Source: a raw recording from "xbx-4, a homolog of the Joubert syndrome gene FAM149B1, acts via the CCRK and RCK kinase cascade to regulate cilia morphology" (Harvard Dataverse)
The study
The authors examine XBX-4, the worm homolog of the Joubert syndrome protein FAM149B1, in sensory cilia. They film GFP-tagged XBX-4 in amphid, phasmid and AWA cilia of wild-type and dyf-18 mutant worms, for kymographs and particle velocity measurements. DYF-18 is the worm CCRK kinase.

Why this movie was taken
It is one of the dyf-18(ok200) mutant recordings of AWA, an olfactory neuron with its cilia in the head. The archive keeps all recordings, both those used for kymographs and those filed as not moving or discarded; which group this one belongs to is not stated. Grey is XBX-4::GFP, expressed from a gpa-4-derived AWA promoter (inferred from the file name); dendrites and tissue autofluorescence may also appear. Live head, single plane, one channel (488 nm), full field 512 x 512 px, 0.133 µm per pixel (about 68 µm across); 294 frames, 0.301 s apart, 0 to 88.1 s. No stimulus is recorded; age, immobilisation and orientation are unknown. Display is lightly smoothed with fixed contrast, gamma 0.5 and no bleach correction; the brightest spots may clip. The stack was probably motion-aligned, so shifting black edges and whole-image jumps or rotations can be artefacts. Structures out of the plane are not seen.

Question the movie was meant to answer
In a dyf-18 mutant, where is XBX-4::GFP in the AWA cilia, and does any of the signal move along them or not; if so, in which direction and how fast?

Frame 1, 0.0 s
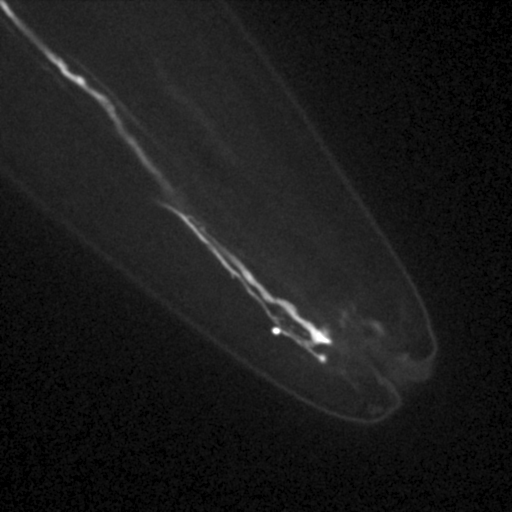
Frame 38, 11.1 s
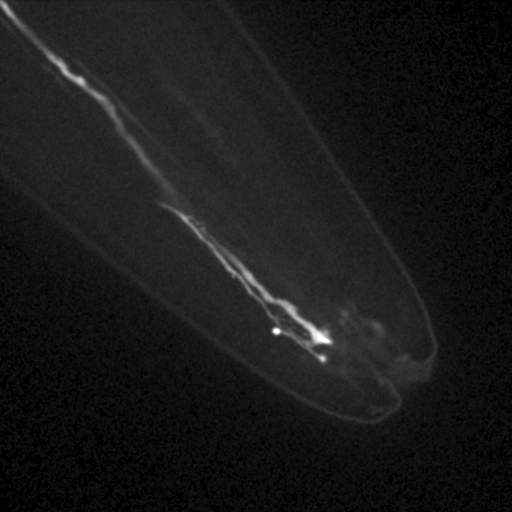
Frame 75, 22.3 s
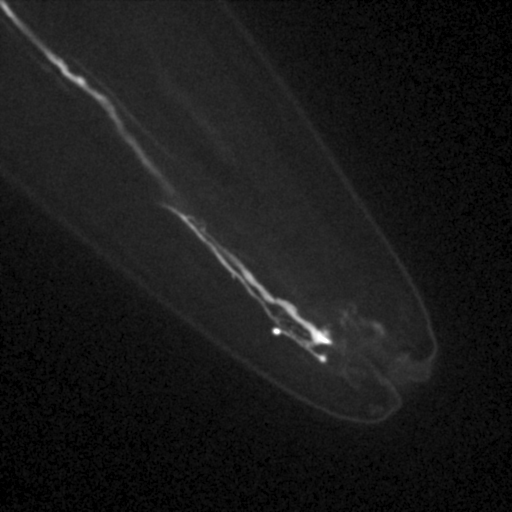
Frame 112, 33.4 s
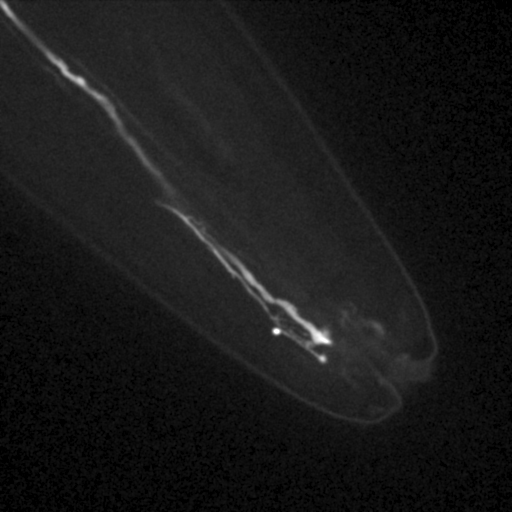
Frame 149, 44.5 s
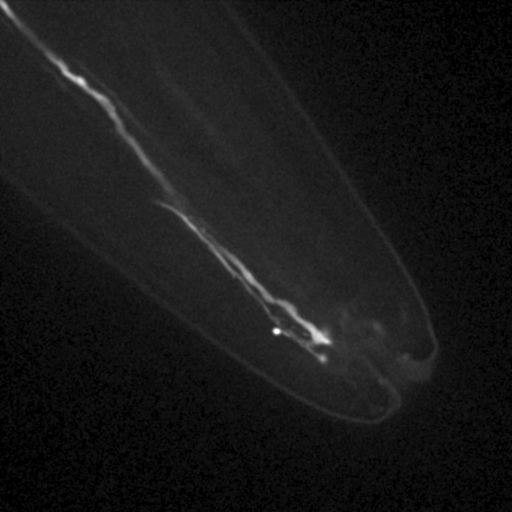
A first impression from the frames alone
XBX-4 keeps two-way, IFT-like traffic without DYF-18, along a process that runs backward beside its own dendrite. From the movie as tracked in the earlier notes: trains leave the entry strand every 2 to 3 s and move posteriorly at about 1.1 to 1.3 µm/s, some for nearly 20 µm, while weaker ones return at about 1.5 to 1.7 µm/s. Known from other work: OSM-3 and dynein move IFT cargo at similar speeds, and dyf-18 AWA cilia can be very long and unbranched. Inference: XBX-4 can stay coupled to IFT without this kinase, and the process is an overgrown cilium turned away from the nose. A backward course is not by itself a mutant trait, because XBX-4-filled processes also run back in a wild-type recording. The length (at least 23 µm), near lack of branches and sustained traffic are the features to compare.

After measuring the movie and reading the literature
XBX-4 moves both ways without DYF-18
In one worm lacking the kinase DYF-18, a fluorescently tagged ciliary protein travels in frequent trains along a thin, roughly 24 µm process that runs backward beside the nerve cell's own dendrite, at speeds like those of ordinary ciliary transport, with a few trains coming back.

What would decide the mechanism could not be tested: no movie carries an IFT, transition-zone or axoneme marker, and each is a single plane. The movement itself is secure.

In this dyf-18 head the AWA dendrite runs to the nose and a thin process runs back beside it. A map of fast brightness change shows that process as a bright line while the dendrite is nearly dark. A kymograph along its 22 µm shows dense posterior tracks and a few crossing back. Posterior trains move at 1.1-1.3 µm/s, pass every 2-3 s (3-7 s if only bright ones count), and continue after the refocus at 58-62 s. The correlation (0.55) is almost six times the largest value when short stretches are shifted independently in time; the dendrite in the same frames gives 0.07. Smoothing, the gamma display or alignment would affect both alike and so cannot produce it. Projection matters only for where the process appears to start. Runs of nearly 20 µm are visible by eye but not established statistically.

Return traffic is sparse. Fourteen 6 µm tracks in three windows beat the 99% null in 57 s, some probably the same train, at about 1.4 µm/s distally and 2 µm/s or more nearer the base. Bulk and long-lag tests for return were negative. The reader's 1.5-1.7 µm/s fits only the distal half.

Followed backward in time, the trains first appear at the dendrite's edge about 6.6 µm behind its tip, not through the strand carrying the deposit. In-focus trains added there would have been detected; out-of-focus ones might not.

The best reading is an elongated, sparsely branched cilium with ordinary IFT on which XBX-4 rides without DYF-18 (about 75%). Frequency, speed, one-end origin and the known elongation of dyf-18 cilia fit. A periciliary branch or neurite is the main rival.

Of five other movies, one dyf-18 animal repeats posterior traffic clearly, at 1.5 µm/s; a wild-type and a dyf-18 process show it marginally; one is negative and one untestable. None shows clear two-way traffic. Genotypes therefore cannot be compared. Backward processes of about 20 µm also occur in wild type, so direction is not a mutant trait and length is not shown to be one.

The archive lists kymographs and velocities of XBX-4::GFP in wild-type and dyf-18 AWA cilia, so the central claim is what the authors set out to measure; their paper could not be opened. The nearest paper opened gives the cilia shapes but no movement. What remains is the backward geometry and lateral start, in one animal.

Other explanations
1. Ectopic branch of the periciliary compartment, or a neurite, carrying vesicles or free-kinesin transport (about 18%). For: lateral start beside the thick dendrite; PCMC branches are reported in AWA; no ciliary marker. Against: those were described for loss of IFT, whereas this process carries dense regular trains, and the dendrite shows no comparable traffic. Test: transition-zone and IFT markers, not available.
2. Process of another labelled cell (about 6%). Cannot be excluded in one plane; if it is another cell's cilium the movement would still be IFT-like. Test: z-stack, not available.
3. Alignment, focus or illumination artefact (<1%). Against: position-dependent lag, block-shift null, dendrite control in the same frames.
4. Backward course or great length as a dyf-18 effect: direction is not supported, since wild-type wt_074 also has a backward XBX-4-filled process of about 20 µm. Length and branching were not counted in enough animals (2 wild-type movies) to test.

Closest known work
Nearest opened: PMC9391949: dyf-18 CCRK and dyf-5 RCK loss elongates cilia; the kinases shape AWA cilia; XBX-4 regulates DYF-18. Same mutant and neuron; no XBX-4 movement.
Nearest overall: PMC8692433 (source; not open): by its record, the same reporter, genotype and measurement. What is left over is only the backward geometry and lateral start in one animal.
PMC6482063 (Maurya 2019; not open): CCRK and MAK in cilia branching and length; known here only through PMC9391949 and a citation in PMC11593760.
PMC11593760 (passages opened): OSM-6 IFT measured in the AWA stalk; ectopic PCMC branches when IFT is lost. No dyf-18, no XBX-4.
PMC13126320 (passages opened): xbx-4 behaviour and AWA shape; no transport.
PMC3555793 (opened): MAK-family kinases and IFT speed in mammalian cells.
PMC11043347 (passages opened): IFT entry kinetics; context only. PMC11217292 (passages opened): hyperactive OSM-3 in aberrant neurites, suppressed by dyf-5 mutation; no XBX-4 or dyf-18.

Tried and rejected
The strand through the round deposit as the trains' track: rejected, they come by a short strand from the dendrite side. Return speed from bulk correlation: not above null, so individual line tracks were used. Whole-movie kymographs of the other movies were dominated by focus jumps and sideways movement; re-run on quieter windows with common-mode removal. The time-shuffle null was too lenient (the dyf-18_035 dendrite, wt_058 main and dyf-18_044 loop all beat it); an independent block-shift null then removed wt_058 main, the dyf-18_044 loop and, together with its weak score, dyf-18_031; the dyf-18_035 dendrite was not re-tested. Linking trains across 12-21 µm by correlation failed. wt_074 covers only 6.3 s and gave no usable shuffle null.

